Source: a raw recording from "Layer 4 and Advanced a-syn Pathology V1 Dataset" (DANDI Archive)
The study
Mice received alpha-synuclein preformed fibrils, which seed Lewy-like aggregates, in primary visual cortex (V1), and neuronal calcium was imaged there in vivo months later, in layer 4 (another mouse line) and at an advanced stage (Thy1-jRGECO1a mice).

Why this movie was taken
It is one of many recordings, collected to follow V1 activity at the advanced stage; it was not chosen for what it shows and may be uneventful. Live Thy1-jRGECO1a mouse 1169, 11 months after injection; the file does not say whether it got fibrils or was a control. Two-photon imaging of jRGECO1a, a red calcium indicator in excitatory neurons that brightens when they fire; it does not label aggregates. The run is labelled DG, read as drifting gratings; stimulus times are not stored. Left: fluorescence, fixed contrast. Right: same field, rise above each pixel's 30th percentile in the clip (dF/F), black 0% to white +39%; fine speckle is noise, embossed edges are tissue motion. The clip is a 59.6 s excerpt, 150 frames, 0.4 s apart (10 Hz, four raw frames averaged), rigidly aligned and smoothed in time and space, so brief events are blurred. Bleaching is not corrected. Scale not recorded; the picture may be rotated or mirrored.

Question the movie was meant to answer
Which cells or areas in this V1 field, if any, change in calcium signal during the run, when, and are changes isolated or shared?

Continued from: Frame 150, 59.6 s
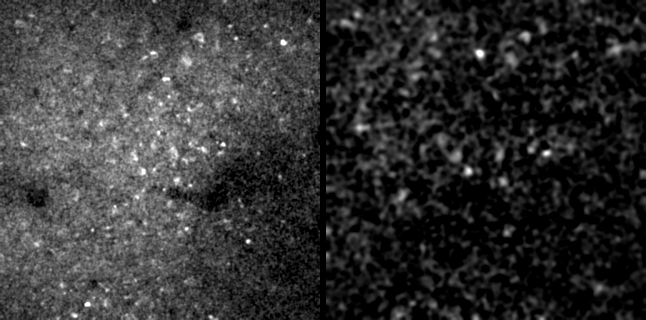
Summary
Excitatory neurons in this V1 field fire sparsely and briefly, over a neuropil that rises and falls about every 4 s. Spikes admit calcium, jRGECO1a brightens, and the signal fades as calcium is cleared. The neuropil crests near 5, 9, 13, 17, 21, 25, 29, 33, 37, 40, 45, 49, 52 and 57.6 s, a mean swing of about 5% that carries 40% of its variance. The field around and below the vessel leads the opposite upper field by about 0.6 s. Several cells fire at fixed points of this beat: the crescent-shaped side cell near 2, 10, 14, 26, 34, 42, 46 and 54 s, and a far side-edge cell on most beats. Others fire in turn. Deeper neuropil troughs, 6 to 10% down, come at 15.2, 27.2 and 55.2 s.

Depth shifts do not explain the beat: fine gaps are equally deep relative to the neuropil at crests and troughs, and static structures do not alternate. A small sideways slide affects about 7 to 11 s, and brief motion streaks appear near 57 s.

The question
Largely answered for cells, areas and timing. Changes are both shared and isolated. The whole neuropil is shared, and its beat is probably driven by the gratings: it is as strong in this mouse's other grating run and absent from its unstimulated run over the same field. It scales with tissue brightness, so it is not stray screen light. Among cells with at least four transients, 17 of 75 lock to 4 s, against 4 of 66 unstimulated, about chance. Most remaining somatic activity is isolated or staggered. The best local groups are the elongated soma and two neighbours above the vessel shadow, together near 32 and 52 s and weakly near 45 s, and two upper cells rising together from 51 s. The neighbouring pair above the vessel's end is not a fixed unit: together near 19, 23, 31 and weakly 50.5 s, yet the upper fires alone near 35, 41, 45, 47.6 and 57 s and the lower mainly alone near 7, 39 and 58.5 s; over the clip their correlation is about zero. The 32.8 s frame shows the elongated soma strongly active and the pair's lower member still raised. Without stimulus times, direction tuning cannot be read; without treatment or an aggregate label, neither can pathology.

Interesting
1. The 4 s neuropil beat. In other mice, V1 neuropil answers gratings more reliably than nearby cells [PMC5519560], which this resembles. Confident in the rhythm, fairly confident that the stimulus drives it, unsure why the lower field leads; retinotopy is a guess. Test with stimulus times, blank trials and a retinotopic map.

2. The crescent-shaped cell peaks about a second after the neuropil crest and skips beats. Direction tuning, adaptation or arousal could do this. Confident in the timing, low on cause. Test by sorting responses by direction, with running and pupil records.

3. The deep troughs. Static puncta keep their contrast, so uniform dimming is unlikely; the unstimulated run has one similar drop, so gratings are not required. A network pause is my guess, with low confidence. Test with local field potentials and a calcium-independent dye. Some puncta are probably lysosomal indicator, known in this line [PMC6181368; PMC4846379], but the brightest clip the display, so their lack of dF/F is uninformative.

